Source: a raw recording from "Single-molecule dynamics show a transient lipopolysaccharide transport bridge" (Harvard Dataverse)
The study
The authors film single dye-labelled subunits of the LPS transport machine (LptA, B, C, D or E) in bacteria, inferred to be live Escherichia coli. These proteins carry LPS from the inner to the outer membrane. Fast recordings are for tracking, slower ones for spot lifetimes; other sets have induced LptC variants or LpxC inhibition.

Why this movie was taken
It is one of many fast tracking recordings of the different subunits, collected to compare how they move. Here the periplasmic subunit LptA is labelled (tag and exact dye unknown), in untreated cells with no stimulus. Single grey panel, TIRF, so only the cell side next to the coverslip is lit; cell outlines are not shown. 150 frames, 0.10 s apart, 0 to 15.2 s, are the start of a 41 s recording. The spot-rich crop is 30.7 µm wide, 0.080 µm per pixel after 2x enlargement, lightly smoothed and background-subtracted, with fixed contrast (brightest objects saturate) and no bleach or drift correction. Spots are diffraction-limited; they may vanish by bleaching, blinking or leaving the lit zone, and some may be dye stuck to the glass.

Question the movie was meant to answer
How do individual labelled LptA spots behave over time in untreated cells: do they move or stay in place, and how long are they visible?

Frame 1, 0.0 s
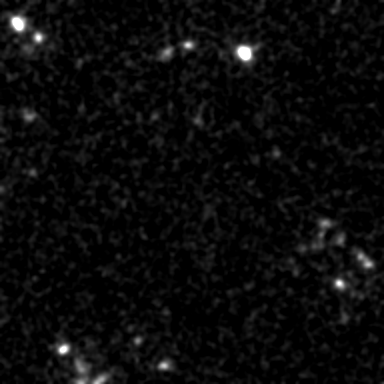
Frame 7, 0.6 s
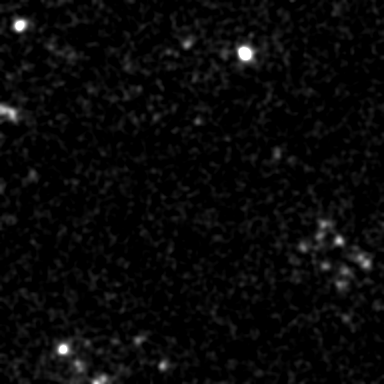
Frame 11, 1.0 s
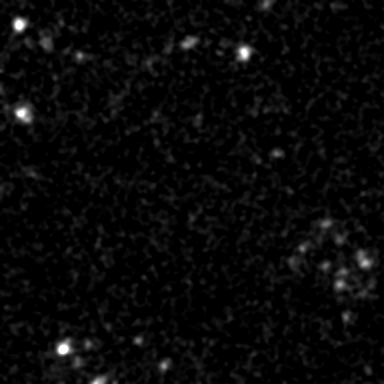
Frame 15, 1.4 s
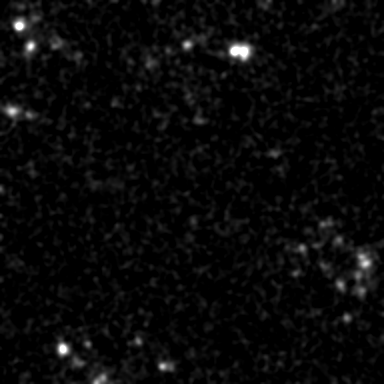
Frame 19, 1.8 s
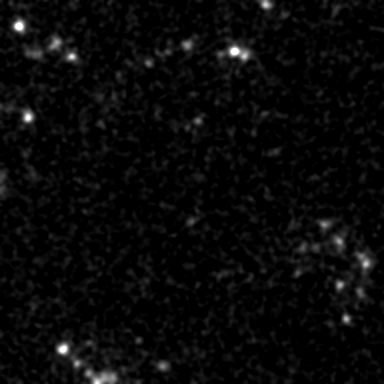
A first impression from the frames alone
One place repeatedly concentrates mobile LptA, with spreading in between. Seen: compact signal returns within about 0.3 µm of one place (for example 0.4, 1.8-2.2, 4.1-4.6, 8.0-9.2 and 11.1 s). Between these, LptA is a smear or two spots 1-2.5 µm apart. The compact signal broadens and shifts about 0.6 µm in one exposure at 4.7 s. Known: LptA has no membrane anchor and is held by LptC and LptD. Inference: a longer-lived LptC or LptD platform may capture and release LptA several times within 12 s, implying LptA exchange without loss of the rest of the machine. Blinking of a held dye plus a second mobile molecule is not excluded, but the alternation of spread and compact signal is more than blinking alone predicts.

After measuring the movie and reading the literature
One spot in a cell repeatedly holds LptA
In one bacterium, bright LptA signal kept returning to one point while other LptA molecules roamed nearby, but the film does not show that the same point repeatedly catches and releases molecules, and a flickering fixed dye remains as likely or likelier.

Repeated capture needs mobile LptA to arrive, stop, leave and be replaced at a site that stays. The decisive test, imaging LptD or LptC in a second colour or an LptA that cannot bind them, cannot be run here, and the arrival tests came out against it: in 0 of 3 strong episodes was another spot within 1 µm in the frame before, and in 0 of 3 was the summed cell signal conserved.

What is seen is one point in one cell. LptA is soluble in the periplasm and joins inner- and outer-membrane parts of the LPS bridge (established). Spots lie within 0.3 µm of the point in 72 of 150 frames, nearly all in the first 12 s, in nine bright episodes. Steps there have a median of 0.09 µm against 0.42 µm elsewhere in the cell. Two to four simulated walkers at D 0.2-0.4 µm²/s never dwelt as long (0 of 360 runs), but at D 0.1 some did (2-5%), and the number of visits is not exceptional. LptA is probably held there; that it is held many times over is not shown.

The cell contains several labelled molecules. Site and mobile spots are seen together in 28 frames, and the 4.7 s event ends in two or more bodies with more light than before. One LptD spot, in an integral outer-membrane protein, blinks on and off through eight episodes in place, so flicker can make returns. A fixed, flickering LptA with independent mobile ones is my best account, at about 0.55.

It has its own difficulties. After 2 of 3 strong offsets even the dim signal disappears, which an independent resident does not explain. Two of three offsets are followed by a spot within 1 µm, against 23% of frames. Site and mobile frames coincide slightly less often than chance (28 against 34.9). I also dropped the reading that the brighter level is two LptA, because 15 of 115 isolated spots elsewhere are as bright. Capture stays at about 0.17-0.2.

The record itself could contribute. TIRF projects a curved cell end onto a plane and hides molecules outside the lit layer; each 0.1 s exposure blurs moving molecules and so makes held ones look brighter; background subtraction clips faint spread signal; bright spots saturate; the crop cuts the cell, and only 15 of 41 s were available. These could create part of the compact/spread contrast and the failed conservation, but not 0.09 µm steps at one point.

No clear second case appears in 3 other LptA movies. The nearest opened paper, PMC9769973, describes bound and free pools of a different secretion machine. The source paper could not be opened; its title already reports a transient bridge. What would be new, successive LptA visits to one point, is untested.

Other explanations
1. Repeated capture and release of mobile LptA by a lasting platform (about 0.2). The tests it needs: (a) conserved signal on arrival, failed 0 of 3; (b) a mobile spot nearby before arrival, failed 0 of 3; (c) a mobile spot within 1 µm after departure, 2 of 3 (0.9 and 0.7 µm; 1.8 µm at 9.2 s), against 23% of all frames; (d) conserved signal on departure, near-conserved 1 of 3 (50,256 to 44,315 at 9.2 s), lost at 2.4 s, increased at 4.7 s; (e) more separate visits than a confined walk, not met; (f) platform co-imaged or LptA binding mutant, cannot be run. Rise in mobile signal at offsets P=0.09; mean mobile signal equal with site bright or not (17,600 vs 18,000). For: dwells exceed the walk null at D 0.2-0.4; both brightness levels vanish together at 2 of 3 offsets; site and mobile frames coincide slightly less than chance (28 vs 34.9, 3.8% of shifts as low). Arrivals from outside the crop or lit layer cannot be excluded, so failed (a) and (b) weaken but do not refute it.
2. Slow or crowded walkers at a curved cell end (about 0.15). For: D 0.1 matches occupancy and dwell in 2-7% of runs and visits in up to 60%; another favoured point (33,104) is also at the cell end. Against: the 0.42 µm mobile steps and the 0.09 µm steps at the site.
3. Dye on the glass with an unrelated mobile pool (about 0.1). No cell outline in this movie, so not excluded.
Drift: unlikely; one steady spot scatters 0.04 µm over 114 frames. Two other bright objects scatter 0.07-0.14 µm, as expected of merged spots.

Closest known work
Nearest opened: PMC9769973 (passages). Yersinia type III secretion subunits have stationary machine-bound and freely diffusing pools and, as cited there, exchange on a 1-minute scale by FRAP. Same: a soluble part alternating between a machine-bound and a free pool. Differs: cytosolic, another machine, not repeated visits to one point in seconds.
PMC8727689 (passages): LptA needs inner- and outer-membrane docking and is degraded when the bridge disassembles; biochemistry, no single-molecule exchange.
PMC13742822 (abstract only available): cryo-EM of LptB2FGC with LptH; LptH-LptH assemblies; no cell dynamics.
PMC12738788, PMC13181209 (searched within): nothing on live-cell exchange.
PMC10842706 (source, could not be opened): title reports a transient bridge; probably closest of all.
PMC7237710 (not opened, abstract): thanatin targets LptC-LptA.
Left as new, if true: successive LptA visits to one point within 12 s. This is not established here.

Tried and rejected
- Signal conservation at strong switches: 0 of 3 onsets, 1 of 3 offsets near-conserved; limited by saturation, clipping at zero and the crop edge.
- Approach and departure of a neighbouring spot: 0 of 3 and 2 of 3.
- Site versus rest-of-cell flux: r=+0.20 (+0.30 for differences), not the negative relation capture predicts; overlapping apertures may add to it.
- Two brightness levels as resident plus visitor: not kept, since isolated mobile spots also reach the upper level and both levels vanish together at 2 of 3 offsets.
- Confined-walk null: first run crashed, second with 2 walkers, widened to 2-4 walkers. It assumes an inferred outline and does not model going dark or leaving focus.
- Movie-wide recurrence per dwell: 2.14 main, 1.11-2.02 other LptA, 0.66 LptC, 2.41 LptD, ring expectation 0.00-0.10; not diagnostic.
- Eight literature searches: no report of repeated LptA capture at one site.

